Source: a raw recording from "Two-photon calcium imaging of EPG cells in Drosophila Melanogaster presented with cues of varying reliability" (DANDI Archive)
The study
The authors image EPG (head-direction) neurons in Drosophila to ask how cue reliability shapes the head-direction signal and how cues are combined and learned. EPG axons tile the glomeruli of the protocerebral bridge; each half maps the full circle of directions.

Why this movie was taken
It is one of many recordings, not chosen for what it shows. A head-fixed adult female (fly 59, 60D05/GCaMP7f) walks on a ball in closed loop, so the cue moves with its turns. Wind alone until 19.8 s (end of a 589 s block), then bright stripe alone, before any cue conflict. Recorded cumulative heading: near -23° from 3 to 10.5 s, -68° at 18 s, 15° at 21 s, 336° at 31.5 s, 616° at 49.5 s, 555° at 58.5 s. GCaMP7f brightens with calcium. Top: two-photon fluorescence, mean of 12 planes; bottom: rise above each pixel's 20th percentile, where leftover brain movement also shows. The bridge runs across the frame. 183 frames, 0 to 59.48 s, three volumes averaged per frame (about 0.33 s); rigid motion correction, smoothing, fixed contrast. Depth is lost; scale is not recorded; the picture may be rotated or mirrored.

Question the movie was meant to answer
How, if at all, does EPG activity across the bridge relate to the fly's turning and to the change of cue?

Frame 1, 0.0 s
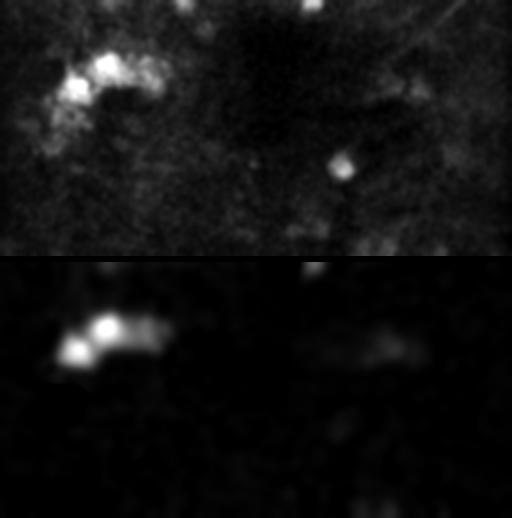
EPG neurons carry the fly's sense of direction. Each has dendrites in one wedge of the ellipsoid body and sends its axon to a glomerulus of the protocerebral bridge, so each half of the bridge holds a full copy of the compass. In other work, recurrent excitation and broad inhibition, including that from Delta7 cells in the bridge, confine activity to one bump. PEN neurons push the bump around as the fly turns, while ring neurons bring wind and visual direction and anchor it, through inhibitory synapses that experience can adjust. The test here is whether the bump follows turning, and whether it shifts when the stripe replaces the wind at 19.8 s.

Now, with wind alone, the compass appears to hold a single heading: in one half, calcium is high in two neighbouring patches, probably adjacent glomeruli, weaker toward the midline and low at the lateral end. The opposite half shows only a faint rise, perhaps the partner bump, dimmed by lower expression or poorer imaging there, so the better-lit half will be the main readout. The isolated round spot below that dim half barely exceeds its own baseline and is probably a cell body or other structure outside the bump. One frame cannot show whether wind anchors this position.

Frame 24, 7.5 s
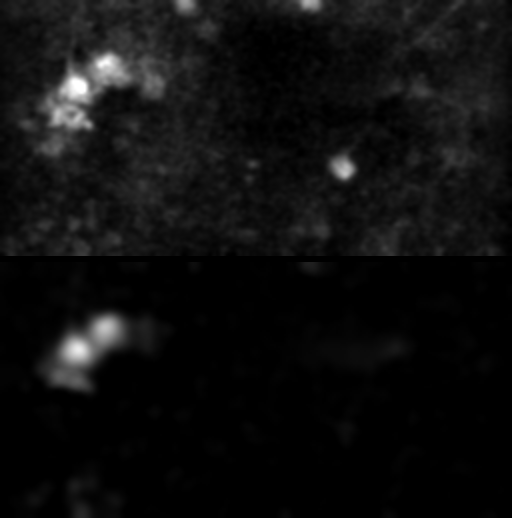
The EPG bump makes a brief lateral excursion, largely recovers, then holds its place and weakens. Between 1.3 and 2.0 s calcium falls in the medial flank and rises in the next patch toward the lateral end; by 3.3 s most of this has reversed. The two central patches stay active throughout, so activity shifts its weight by less than one glomerulus instead of jumping. The recorded heading goes from 1° at 1.5 s to -24° at 3 s, so the excursion is not explained by net turning; it may be a small swerve between the heading samples or a wobble of the bump.

From 3 s the heading stays near -23°, and the bump nearly stays put too, as expected if it tracks heading; it creeps laterally by less than half a glomerulus, mainly because the medial side loses more calcium. The medial flank keeps fading, and after 4.6 s the central patches also dim. This is slow for GCaMP7f decay alone, so EPG firing is probably easing. In other work bump amplitude rises with walking and turning (PMC5440168), so the fly may be standing still, with recurrent excitation and the steady wind input keeping the position. The other half dims as well, too faintly to show a matching step.

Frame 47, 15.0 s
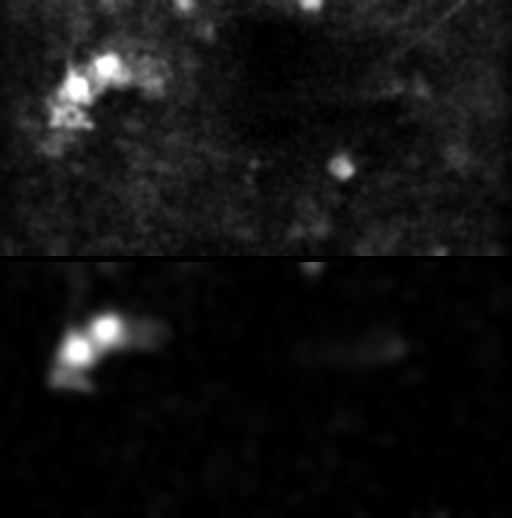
The EPG bump keeps roughly its position but regains strength, as if the compass moves from a quiet state to an active one. Until 11.1 s calcium continues to fall, most in the more medial of the two central glomeruli, so the bump leans laterally while heading stays near -23°. By 12.4 s both central patches have recovered sharply, the medial one most, and its medial flank then rises too. The weight moves back toward the midline by less than one glomerulus, most at 14.4 s, and part of this is lost again by 15.0 s.

The recovery coincides with the end of the steady heading, which is -23° at 10.5 s, -19° at 12 s and -7° at 13.5 s, so the fly has probably begun moving, which would raise EPG firing and PEN drive. The dim half strengthens at the same time, supporting a partner bump. Some brain movement accompanies the change, but the round body does not brighten, so focus alone is unlikely to explain it.

The recorded turn is small, about 16° positive between 10.5 and 13.5 s, and heading is still -11° at 15 s. It cannot account for the medial lean, which more likely reflects the returning strength of the medial patches; these are now near display saturation, so finer shifts cannot be judged.

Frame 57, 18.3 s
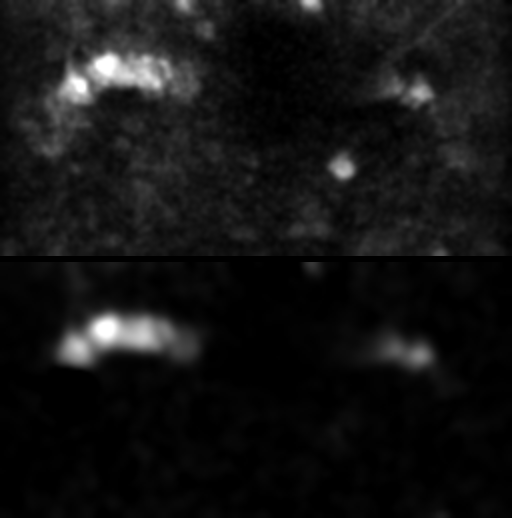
The EPG bump makes its first clear move along the bridge, about one glomerulus, and the size fits the fly's turn. Until 17.6 s the same two glomeruli stay active and the flanks only fluctuate. By 18.3 s the lateral flank has fallen silent, the more lateral central glomerulus has dimmed, the medial flank has risen strongly, and the next glomerulus toward the midline is joining.

In the dim half, two patches brighten and activity spreads away from the midline. Both bumps therefore move the same way across the bridge, as expected of two copies of one compass, and the steady round body argues against focus drift.

Heading is -11° at 15 s, -32° at 16.5 s and -68° at 18 s, a negative turn of 57°, or a little over one glomerulus. The bump moves only near the end of this turn, so it may lag the fly by some tenths of a second, part of which is GCaMP7f and frame averaging. PEN neurons excited by the turn probably pushed the bump, with Delta7 inhibition silencing the trailing side. The stripe is not yet on, so turning under wind alone suffices. The broad bump may partly be lingering calcium signal.

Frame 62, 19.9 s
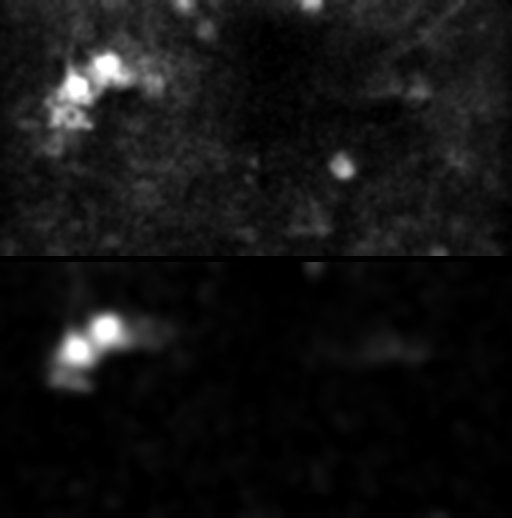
The EPG bump reverses and moves about one glomerulus back toward the lateral end, close to where it sat before the last turn. By 19.0 s the more lateral central glomerulus has recovered and the most medial activity is fading. The lateral flank reappears at 19.3 s, while the medial flank takes until 19.9 s to fall almost silent, a lag that probably includes GCaMP7f decay.

Heading also reverses, from -68° at 18 s to 15° at 21 s, so the bump goes medially in this half with negative turns and laterally with positive ones. PEN neurons of the opposite turning direction are probably now driving it.

The shift begins well before the stripe replaces the wind at 19.8 s, so the cue change cannot have started it, and 19.9 s is too early to judge the stripe's effect. In the dim half, the more lateral patch loses most, leaving a faint medial remnant. This agrees with a partner shift toward the midline but is too weak to prove it.

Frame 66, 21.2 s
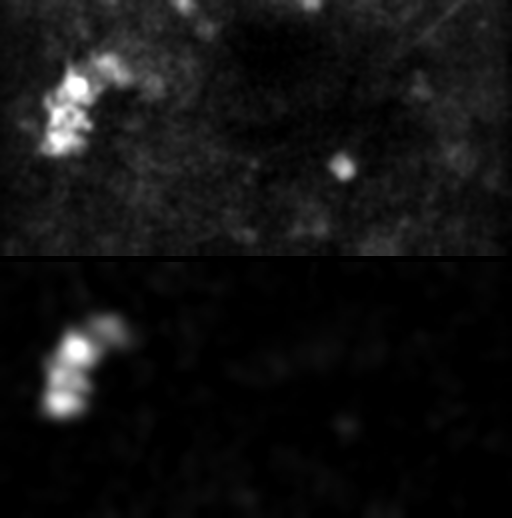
The EPG bump pauses until 20.3 s, then moves on toward the lateral end by about one more glomerulus, now with the stripe on and the wind gone. The lateral-most patch first appears at 20.6 s and brightens through 21.2 s, together with the lateral flank. The more medial central glomerulus dims sharply by 20.9 s, while its lateral neighbour stays strong. Activity thus passes between adjacent glomeruli, as expected if PEN drive excites the leading edge while broad inhibition silences the trailing one.

Heading is 15° at 21 s, 38° positive of its early value, and the bump now sits roughly one glomerulus lateral to where it sat then. The wind-alone mapping therefore still roughly holds, and turning is enough to explain the move. The stripe could contribute, since the step follows its onset within a second, but no separate jump shows. The faint partner activity fades out, so its expected shift toward the midline cannot be followed.

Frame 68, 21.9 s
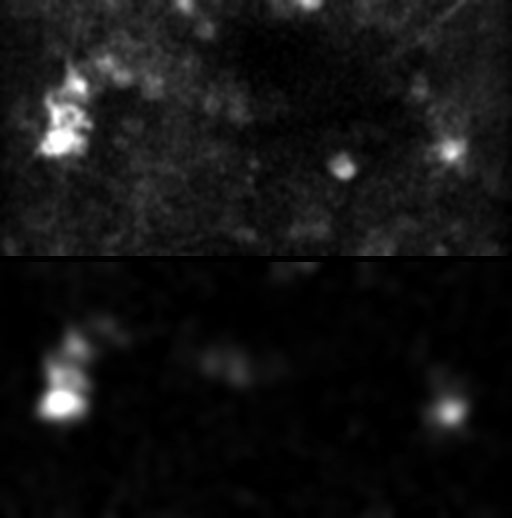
The EPG bump runs off the lateral end of the better-lit half and begins to reappear at the far ends of the map, as expected of a ring laid out twice along a line. The more lateral central glomerulus dims steadily from 21.2 to 21.9 s and its medial neighbour fades almost away, while the lateral-most patch becomes the peak. By 21.9 s faint activity rises near the midline, and the lateral end of the opposite half lights up abruptly after only a trace at 21.6 s. These distant sites represent neighbouring directions, so this looks like wrap-around and not a compass jump.

The steady round body argues against focus drift as the cause. Direction and size both fit a fast positive turn: heading rises from 15° at 21 s to 118° at 22.5 s, about 70° per second, and the bump moves a little over one glomerulus in 0.7 s. The stripe, on for 2 s, need not be invoked. The opposite half is dim only toward the midline; its lateral end signals well.

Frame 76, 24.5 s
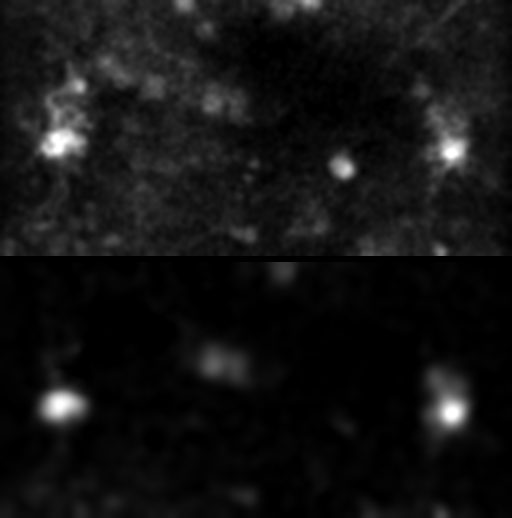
The EPG bump hesitates at the wrap-around point of the map, then continues in the positive-turn direction, ending about one glomerulus beyond its place at 21.9 s. By 22.2 s the midline and the opposite lateral end gain calcium while the better-lit half's lateral flank dims. From 22.9 to 23.5 s this partly reverses, and by 24.5 s the flank is almost silent while the midline pair and the opposite end are strong again. A second patch now appears just medial to that end, as expected for a bump entering from there.

The distant sites trade activity back and forth, which strengthens the wrap-around reading: one bump, shown repeatedly along the bridge, presumably with Delta7 inhibition silencing the trailing side. The midline pair's weight also shifts toward the better-lit half.

The recorded heading gives no sign of a counter-turn: it is 118° at 22.5 s and 157° at 24 s. The setback is thus more likely a wobble of the bump, although a swerve between samples could be missed. Heading has gained over 140° since 21 s, more than three glomeruli, while the bump has gained a little over two. About 3 to 5 s after the stripe came on, the compass begins to fall behind the fly, without any sudden jump.

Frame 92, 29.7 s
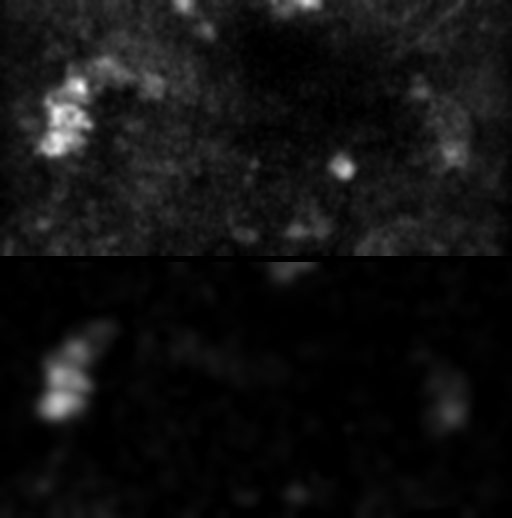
The EPG bump turns back from the wrap-around point and re-enters the better-lit half, moving about one and a half glomeruli in the direction seen earlier with negative turns. At 25.5 s the bump broadens, as the lateral flank regains calcium while the midline pair and opposite end stay active. By 27.1 s the next patch medially joins and the distant sites dim; after a pause, the lateral-most patch loses its dominance by 29.7 s, activity spreads medially, and the distant sites nearly fade. In the opposite half the inner patch weakens before the lateral end, fitting a partner bump leaving there.

The fly's recorded turning does not explain this. Heading rises almost throughout, from 157° at 24 s to 205° at 25.5 s and 268° at 30 s, with only a 6° dip at 27 s, so the bump drifts against the direction that PEN drive from these turns should give. This is the clearest departure so far from the earlier relation. The stripe, on for 5 to 10 s, may be pulling the bump toward a position already linked to that visual direction, or the bump may be drifting under weak anchoring; the movie does not separate these.

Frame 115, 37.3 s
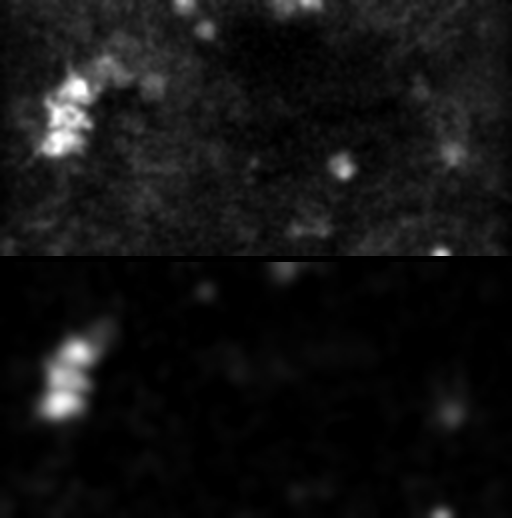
The EPG bump stays near the lateral end of the better-lit half and rocks there by about one glomerulus. It leans medially at 32.4 to 33.7 s, laterally from 34.0 to 35.0 s, medially again at 35.3 to 35.6 s, and furthest laterally at 36.3 to 36.6 s, when the lateral-most glomerulus dominates and the opposite lateral end and the midline side gain calcium, as in earlier positive turns. By 37.3 s it leans medially once more. The last return accompanies a recorded negative turn, from 390° at 36 s to 361° at 37.5 s, though it is larger than that turn predicts. New spots outside the bridge suggest some brain movement, but the reciprocal exchange argues against focus alone.

Heading at 31.5 s (336°) matches the early direction of -23°, yet the bump sits roughly one and a half to two glomeruli more lateral. The fly reached this heading through a nearly full positive circuit, with heading climbing through 205°, 248° and 268°, and the bump did not make that circuit. Between 30 and 36 s heading gains another 122° while the bump ends only about one glomerulus further. The compass therefore follows some turns in direction but not their sum, which fits low gain or drift better than a single new offset set by the stripe.

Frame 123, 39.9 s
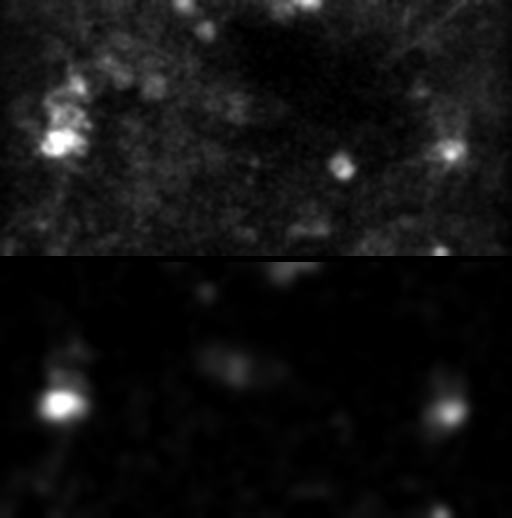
The EPG bump moves toward the lateral end of the better-lit half by about one glomerulus, in the direction seen earlier with positive turns, and again begins to wrap around. It goes in two steps. By 38.2 s the most medial of the three active glomeruli dims sharply and its faint medial flank disappears, while the opposite lateral end and the midline side gain calcium. After a pause, the middle glomerulus fades by 39.5 to 39.9 s, leaving the lateral-most one dominant.

The leading sites rise over a second before the middle glomerulus falls silent. PEN drive followed by broad inhibition could produce this order, though slow GCaMP7f decay probably adds to the lag. The steady round body again argues against focus drift.

The direction fits the recorded turn, from 361° at 37.5 s to 413° at 39 s and 462° at 40.5 s. By 39.9 s the fly has turned about 80°, nearly two glomeruli, and the bump has covered a little over one, so it follows but undershoots. The shift comes 18 to 20 s after stripe onset, so turning explains it better than the cue change.

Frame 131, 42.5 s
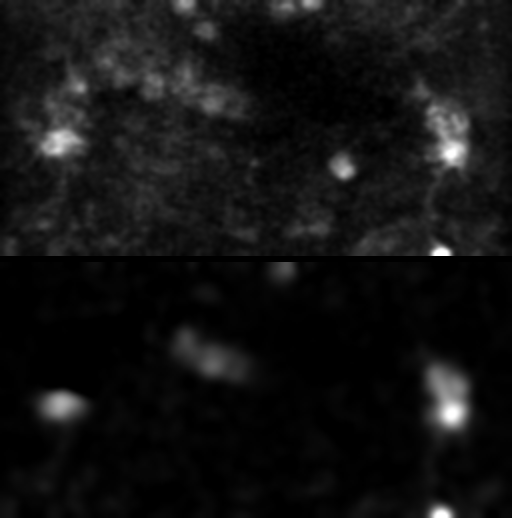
The EPG bump passes through the wrap-around point and moves on by about one glomerulus, this time without a visible setback. Behind it, the middle glomerulus of the better-lit half falls silent by 40.9 s and the lateral-most one dims steadily from 41.2 s. Ahead, the opposite lateral end brightens and its medial neighbour joins strongly by 42.2 s, while activity near the midline spreads into the better-lit half, recruiting another patch by 42.5 s.

Loss and gain at separated sites amount to the same shift along the bridge, as expected of one ring mapped twice. The direction matches the recorded positive turn, 462° at 40.5 s to 543° at 42 s, so continued PEN drive is the likely cause. Since 39.9 s, however, the fly has turned roughly 100°, over two glomeruli, so the bump covers only about half of the turn.

The spot below the opposite lateral end brightens with that glomerulus, and a thin process runs between them. It may be an EPG cell body, but it lies at the very edge of the imaged field, where small brain movements change how much of it is seen, so its brightening is weak evidence.

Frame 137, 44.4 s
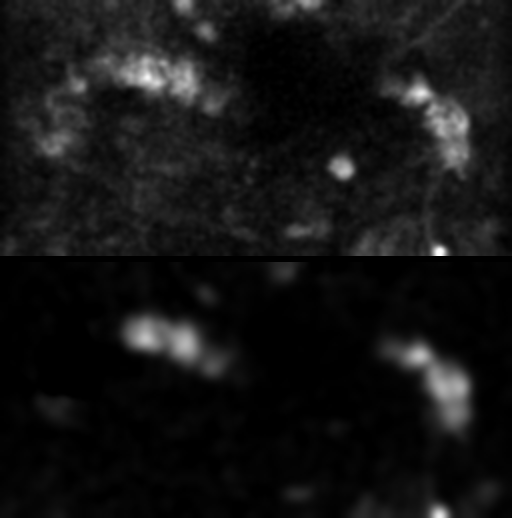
The EPG bump first holds its position, then moves quickly, by about one and a half glomeruli. Until 43.8 s the same sites stay active and change little. The fly has slowed but not stopped, since heading still rises from 543° at 42 s to 570° at 43.5 s. At 44.1 s the leading edge starts to recruit new glomeruli, and by 44.4 s two strong patches stand further from the midline in the better-lit half, while its lateral-most glomerulus falls nearly silent. In the opposite half, activity spreads medially from the lateral end, which dims.

Both halves shift the same way along the bridge, now with a strong partner bump to show it. The direction matches the positive turning, but the size does not: at 45° per glomerulus the step is near 70° in about 0.7 s, whereas heading rises only 24° between 43.5 and 45 s. The bump may be catching up after lagging behind the turns of the last seconds, or moving on its own. Movement raising EPG firing could explain why the leading patches also brighten.

The spot at the edge of the field drops out at 43.8 to 44.1 s, so the brain shifts just then, but the round body stays steady and both halves exchange activity between neighbours. With the stripe on for over 24 s, the cue change itself is an unlikely trigger.

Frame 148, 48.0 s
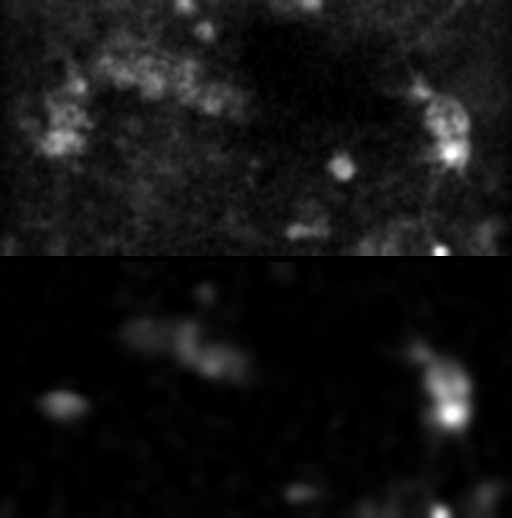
The EPG bump overshoots slightly, then swings back and forth by about one to one and a half glomeruli, ending near its place before the last step. At 45.1 s activity edges further in the positive-turn direction in both halves. By 45.8 s it has reversed: the leading patches of the better-lit half dim, its medial end gains weight, and both lateral ends brighten. By 46.7 s the leading patches recover and the lateral ends dim. From 47.4 to 48.0 s the bump reverses again, with the opposite lateral end now the peak.

Each swing takes about a second or less, as if the fly swerves and PEN neurons of the two turning directions take over in turn. Heading supports this only for the last swing, falling from 611° at 46.5 s to 570° at 48 s, about one glomerulus. For the first reversal it gives no match, rising from 594° to 611° between 45 and 46.5 s, although a brief swerve between samples could be missed. Fine processes outside the bridge fade at the reversals, so brain movement may exaggerate them, but the reciprocal exchange across both halves and the steady round body fit a moving bump. With the stripe on for 25 to 28 s, these repeated reversals do not look like a single re-anchoring.

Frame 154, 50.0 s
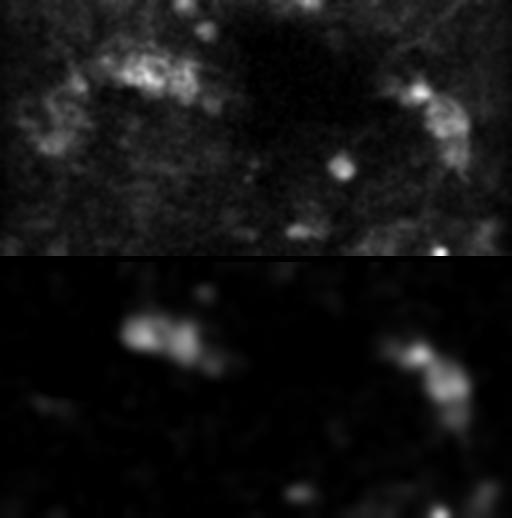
The EPG bump drifts about one glomerulus further in the negative-turn direction, then sweeps back quickly in the positive direction by about two. From 48.4 to 49.0 s the better-lit half's lateral end brightens and recruits its inner neighbours, while the patches further from the midline and the opposite half's inner glomeruli dim. The reversal starts weakly at 49.3 s. By 49.7 s that lateral end has collapsed, two strong patches stand away from the midline, and the opposite half's activity has moved medially, continuing to 50.0 s.

Both copies move together while the round body stays steady. Heading rises from 570° at 48 s to 616° at 49.5 s, so a positive turn is probably driving PEN neurons, with inhibition clearing the trailing side. The sweep spans roughly 100° of the map in one second against 46° of recorded net turn, so the bump now overshoots the turn, after undershooting in the earlier turns under the stripe.

The spot below the opposite lateral end stays bright at 49.7 s as that glomerulus dims, so nothing ties it clearly to that glomerulus.

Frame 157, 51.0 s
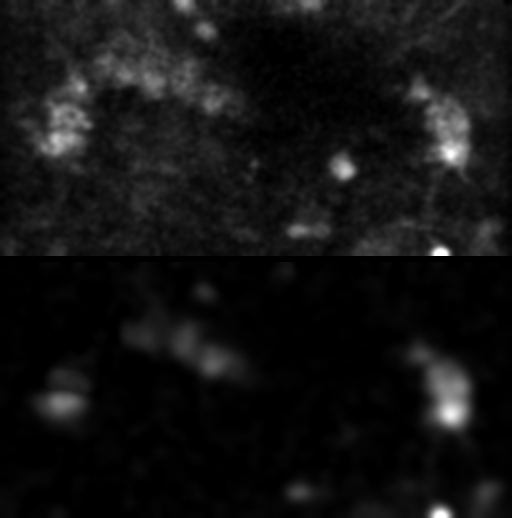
The EPG bump reverses again and swings back nearly one and a half glomeruli in the negative-turn direction, undoing much of the last sweep. It starts weakly at 50.3 s and is clear by 50.7 s. In the better-lit half, the two strong patches fade, the one further from the midline first, while the patch nearest the midline and then the lateral end gain calcium, with a faint inner neighbour joining that end by 51.0 s. In the opposite half the inner patch dims and the lateral end becomes the peak. The old patches linger, probably in part through slow GCaMP7f decay.

Both copies shift the same way while the round body holds steady, so the movement of activity is real. Its cause is less clear: the swing corresponds to more than 60°, yet the recorded heading is 616° at 49.5 s and 614° at 51 s. Either the fly made a brief swerve and had already turned back by 51 s, with the bump lagging, or the bump moved without a turn, as it could if the anchor is weak.

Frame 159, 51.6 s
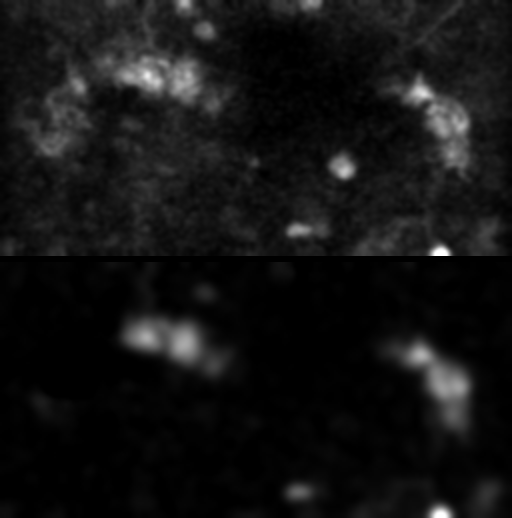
The EPG bump reverses once more and swings nearly one and a half glomeruli in the positive-turn direction, returning close to where it stood at 50.0 s. By 51.3 s the better-lit half's lateral end is fading and the middle of three patches near the midline has become that group's peak. By 51.6 s the lateral end is almost silent, the patch nearest the midline has dimmed, and the two further out are strong. In the opposite half the lateral end gives way to its inner neighbours. Activity passes through adjacent glomeruli, so the bump slides and does not jump.

Heading does not show a matching positive turn: it is 614° at 51 s and 598° at 52.5 s. The out-and-back excursion therefore leaves little net trace in the fly's heading. A quick swerve and return between samples, relayed by PEN neurons of the two turning directions, remains possible, but so does an internal wobble of the bump. The round body stays steady, arguing against focus drift.

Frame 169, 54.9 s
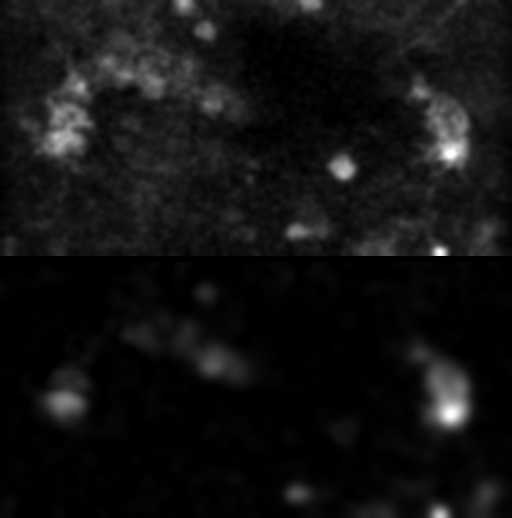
The EPG bump rocks once in the negative-turn direction, returns, then makes a larger swing the same way, ending roughly one and a half to two glomeruli from where it stood at 51.6 s. From 52.6 to 53.3 s the strong patches of the better-lit half dim, its patch nearest the midline gains weight and the opposite lateral end becomes a peak. By 53.9 s all this has reversed. The second swing begins weakly at 54.3 s. By 54.9 s those strong patches have nearly fallen silent, the better-lit half's lateral end has lit up, and the opposite lateral end dominates as its inner neighbours fade.

The recorded heading barely changes meanwhile: 598° at 52.5 s, 589° at 54 s and 591° at 55.5 s. The last swing alone covers more than 80° of the map, so net turning cannot explain it. A brief swerve relayed by PEN neurons could still hide between samples, but the bump appears to be moving largely by itself. The spot at the edge of the field drops out from 52.6 to 53.6 s, so some brain movement accompanies the first swing, though it cannot easily explain gain and loss at adjacent glomeruli in both halves while the round body stays steady.

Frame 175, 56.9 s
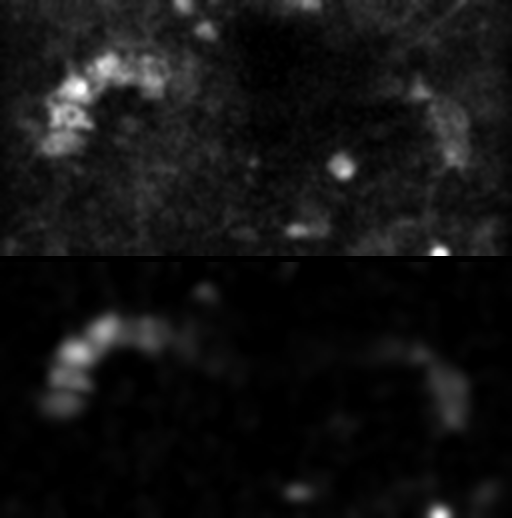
The EPG bump crosses the wrap-around point and travels into the better-lit half, moving roughly three glomeruli or slightly more in the direction seen earlier with negative turns. From 55.2 to 56.2 s it moves slowly: the lateral-most glomerulus brightens and recruits its two inner neighbours, while the opposite lateral end and the midline side weaken. Then it speeds up. By 56.9 s the third and fourth glomeruli from the lateral end are the peak, the lateral-most has faded, and the opposite half keeps only weak activity.

Ordered recruitment with a steady round body fits a bump sliding along the map, with inhibition clearing the trailing side. Heading turns the same way, from 591° at 55.5 s to 555° at 57 s, so negative PEN drive probably contributes. That turn is less than one glomerulus, however, whereas the bump covers about two in the last third of a second alone, so turning cannot account for the size of the step.

This bump is near its early -23° position under wind, although heading is about 140° away from that direction. The offset between bump and heading has therefore changed greatly under the stripe.

